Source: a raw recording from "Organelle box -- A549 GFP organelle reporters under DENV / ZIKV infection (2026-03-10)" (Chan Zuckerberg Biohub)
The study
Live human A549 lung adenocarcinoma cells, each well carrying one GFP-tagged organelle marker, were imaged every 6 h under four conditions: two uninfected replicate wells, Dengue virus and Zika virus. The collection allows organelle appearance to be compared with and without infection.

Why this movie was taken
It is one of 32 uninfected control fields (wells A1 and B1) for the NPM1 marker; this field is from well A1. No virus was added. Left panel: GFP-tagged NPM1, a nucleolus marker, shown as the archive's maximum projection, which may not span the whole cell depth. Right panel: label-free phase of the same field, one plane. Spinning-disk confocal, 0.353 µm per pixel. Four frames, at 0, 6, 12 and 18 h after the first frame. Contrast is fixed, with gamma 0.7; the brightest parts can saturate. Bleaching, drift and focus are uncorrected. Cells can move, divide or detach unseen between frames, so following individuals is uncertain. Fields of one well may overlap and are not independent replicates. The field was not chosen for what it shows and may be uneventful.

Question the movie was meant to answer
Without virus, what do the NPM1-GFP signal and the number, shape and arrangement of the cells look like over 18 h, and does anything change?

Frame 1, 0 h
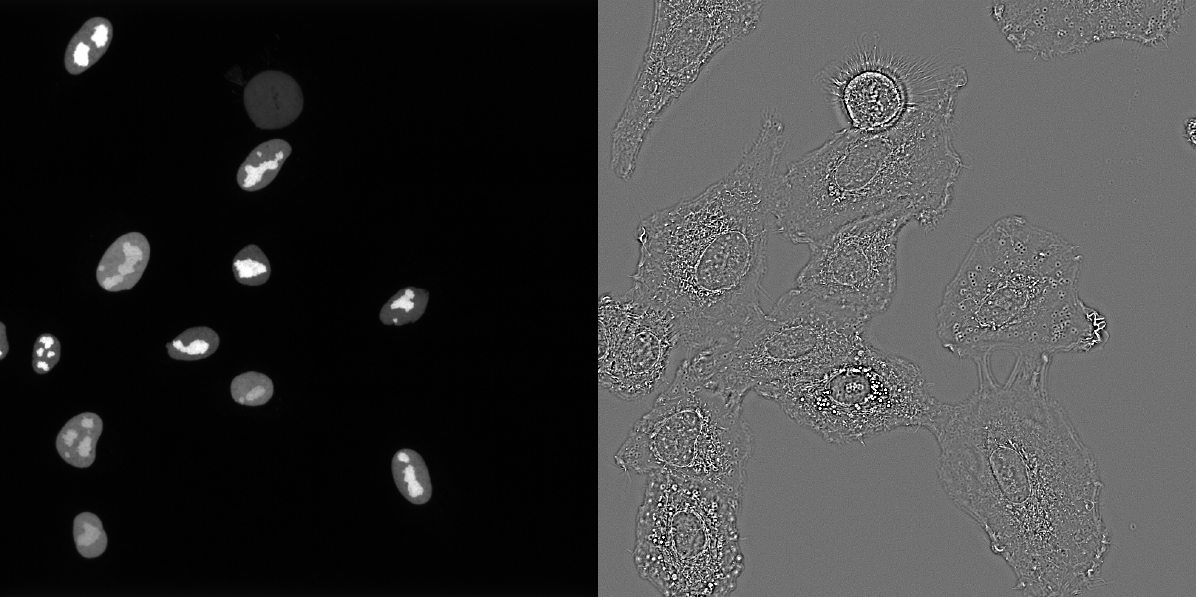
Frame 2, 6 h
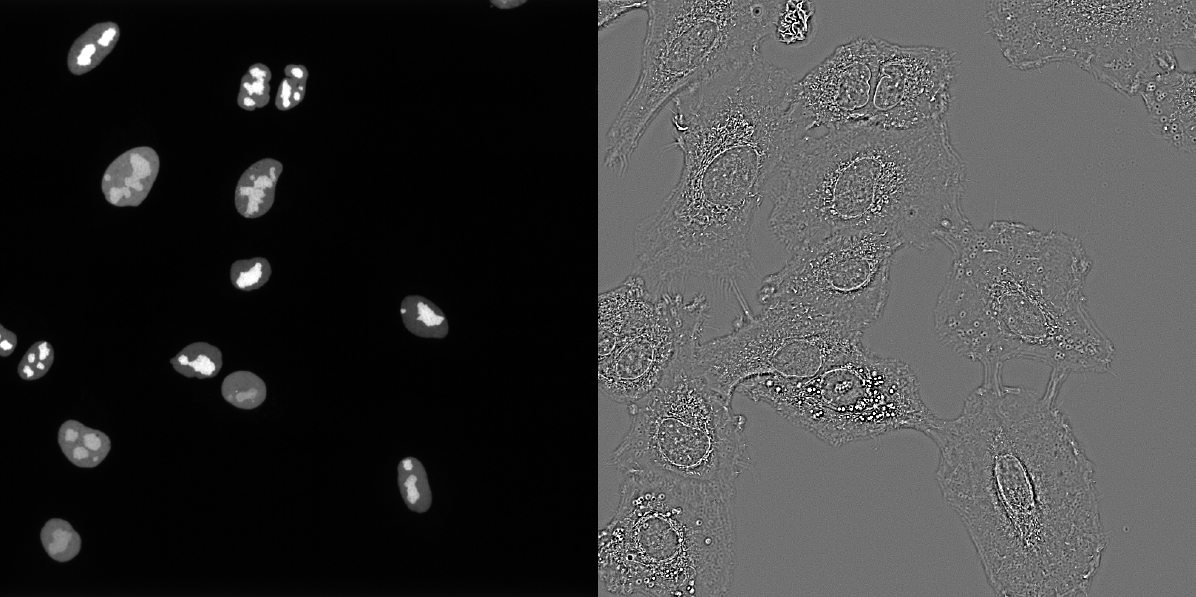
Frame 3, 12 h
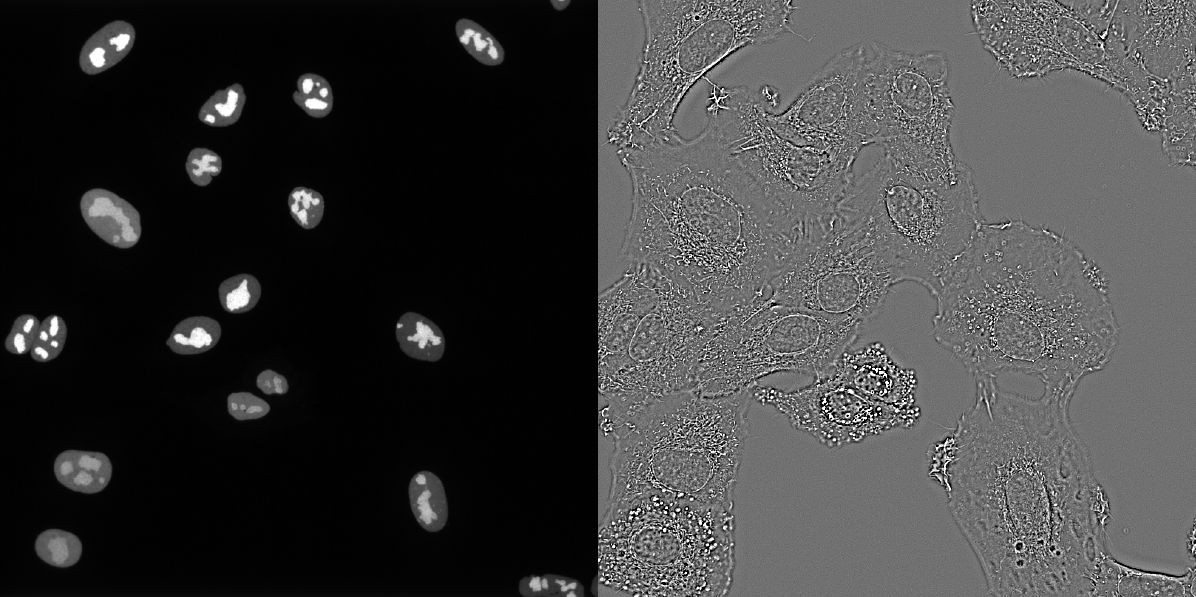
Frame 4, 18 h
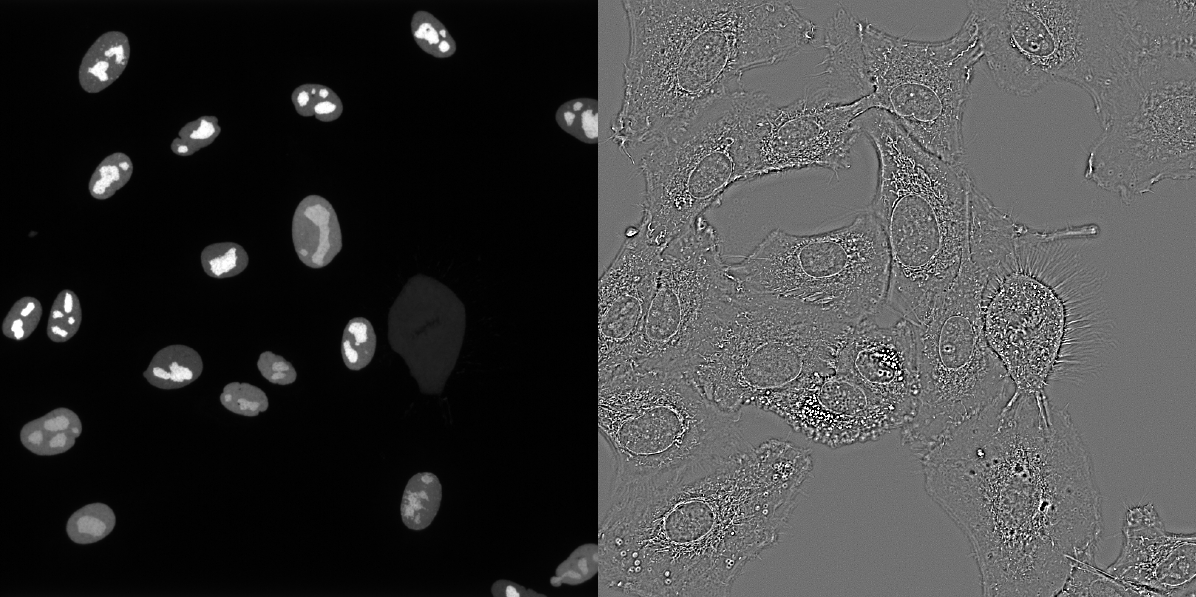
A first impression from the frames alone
One interphase nucleolus progressively fades and becomes ragged, with vacuole-like bodies beside the nucleus. Seen: a single nucleolus loses about half its brightness over 18 h while neighbours stay bright. Dark bodies appear in phase by 12 h and remain at 18 h. NPM1 stays nuclear. By 18 h the nucleus resembles the weakly enriched class. Inference: possibilities are late G2, a local fall in rRNA synthesis, a vacuolar or lysosomal stress response, or a cell caught switching from strong to weak enrichment, which would show how that class arises. A slow 18 h fade is long for mitotic preparation alone. Part of the loss may be depth missed by the projection.

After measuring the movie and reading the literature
One nucleolus fades, then frays, without virus
In one uninfected lung cancer cell the nucleoli lost about half their NPM1-GFP brightness over 18 hours and the larger one looked frayed in the last picture; whether the cell was nearing division or changing for another reason cannot be told because the film ends there.

The nucleolus is where ribosomal RNA is made, and NPM1 marks its outer, granular part. What decides the cause here is missing: no frame after 18 h, no DNA or rRNA marker, no raw stack. The one available test, comparison with nuclei that went on to divide, came out mixed: 3 of 3 dimmed, 0 of 3 frayed like this one.

What is seen is one flat uninfected cell losing nucleolar NPM1-GFP from 0.72 to 0.38 in 18 h. Both of its nucleoli fade, on a measure independent of threshold too. The typical nucleus in the field changes 1-3% per step, and 0 of 5 jump-free chains falls as far (lowest 0.79). Single large steps do occur elsewhere: this cell's last step ranks 4th of 72.

The course has two parts. In the first 6 h nucleolus and nucleoplasm drop together as the nucleus narrows, so projection, geometry or GFP content could have produced that part. Later the loss is selective, and between 12 and 18 h the larger nucleolus frays. Blur cannot produce this: blurring the 12 h image smooths its outline, while the 18 h outline is longer and its nuclear edge sharp. Maximum projection could still hide a change in depth. 'Progressively ragged' is too strong, since fraying is in one frame, and by perimeter alone 52 of 333 nuclei score higher.

Dark bodies beside the nucleus are real. This cell has the highest count, but only 9 of 269 nuclei have any, with no correlation to nucleolar contrast, and a neighbour with many cytoplasmic bodies kept a compact nucleolus and then appeared to enter mitosis. A link is untested.

Approach to mitosis remains the leading account at about 40%. It fits the dimming, a dispersed nucleolus in another uninfected field, and published early departure of NPM1 on mitotic entry. Published loss takes minutes, so it explains the last frame better than the 18 h fade. Interphase loss of integrity is nearly as likely, about 35%: one Zika-well nucleus is frayed at 12 and 18 h and less so at 6 h, without dividing, if it is one nucleus. Optical or expression effects take about 20%. Conversion to the pale class is about 5%, because nucleoplasm falls overall.

The nearest paper opened is PMC9606689; what is left is a single slow case. Nothing is claimed beyond this one cell, and the finding is real but probably ordinary.

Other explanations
1. Interphase loss of nucleolar integrity or reduced rRNA synthesis/stress, about 35%. Seen for: slow course from 0 h; the ZIKV_13 nucleus has similar fraying (perimeter 1.78, 2.29, 2.27; signal 0.51, 0.55, 0.44) and 0 of its 2 followed intervals ends in division, if it is one nucleus. Against: one cell, no rRNA, p53 or stress reporter, infection status unknown; published complete CDK-inhibitor disassembly disperses the granular component, which is not seen here. Untested.
2. Optical, geometric or expression change as the main cause, about 20%. For: the 0-6 h step lowers nucleolus (0.82) and nucleoplasm (0.79) together as the nucleus narrows; whole-nucleus projected signal ends at 0.72. Against: later loss is selective, edges stay sharp (0.51-0.60), and blurring the 12 h image reaches only 0.405 at the strongest blur and lowers perimeter to 1.47, whereas the 18 h image has 0.378 and 2.20.
3. Conversion into the stable pale class, about 5%. Against: nucleoplasm falls overall instead of rising.
4. Vacuolar/lysosomal stress linked to the fade: not supported. Dark bodies and nucleolar ratio do not correlate (Spearman -0.05, p 0.42, n = 269, but only 9 nuclei have any, so low power). 1 of 1 neighbour with many round cytoplasmic bodies had a compact bright nucleolus and then appeared to enter mitosis. The target does have the highest detector count (2), which goes the other way.

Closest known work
Nearest paper opened: PMC9606689 (passages read): live HeLa imaging of BFP-NPM1, fibrillarin and RPA43 through mitosis. Same: NPM1 leaves the nucleolus at mitotic entry; rRNA synthesis falls gradually from interphase to metaphase. Differs: 5 min sampling, components leave within minutes of each other, no 18 h dimming described in the passages read. Left as new: only one unperturbed cell with a many-hour fade before fraying, cause unknown.
PMC8823707 (passages read): chicken DT40 prophase proteomics. Same: NPM1 moves away from chromatin in earliest prophase and this need not mean stress. Differs: biochemical, minutes, before visible change.
PMC10723795 (passages read): drug screen. Same: granular component disperses under stress. Differs: drug-induced, nucleolin/UBF markers.
PMC2172103 (Leung 2004; not opened, seen only as a reference): nucleolar breakdown kinetics in live human cells.
PMC5133708 (abstract only): stress-induced NPM1 translocation to nucleoplasm.

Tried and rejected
Nucleoplasmic speck counting did not separate the target (10, 8, 10, 13; median nucleus 10), so specks seen by eye at 12 h are not used. Perimeter index across movies is confounded by touching and multi-lobed nuclei. The grey-fraction index rises with blur alone (0.48 to 1.09), so perimeter and direct view carry the fraying claim. Nearest-neighbour linking gave false chains; those with jumps were not used. Frame 1 of the ZIKV_13 nucleus was not linked. Search for spontaneous NPM1 dissolution found nothing closer.

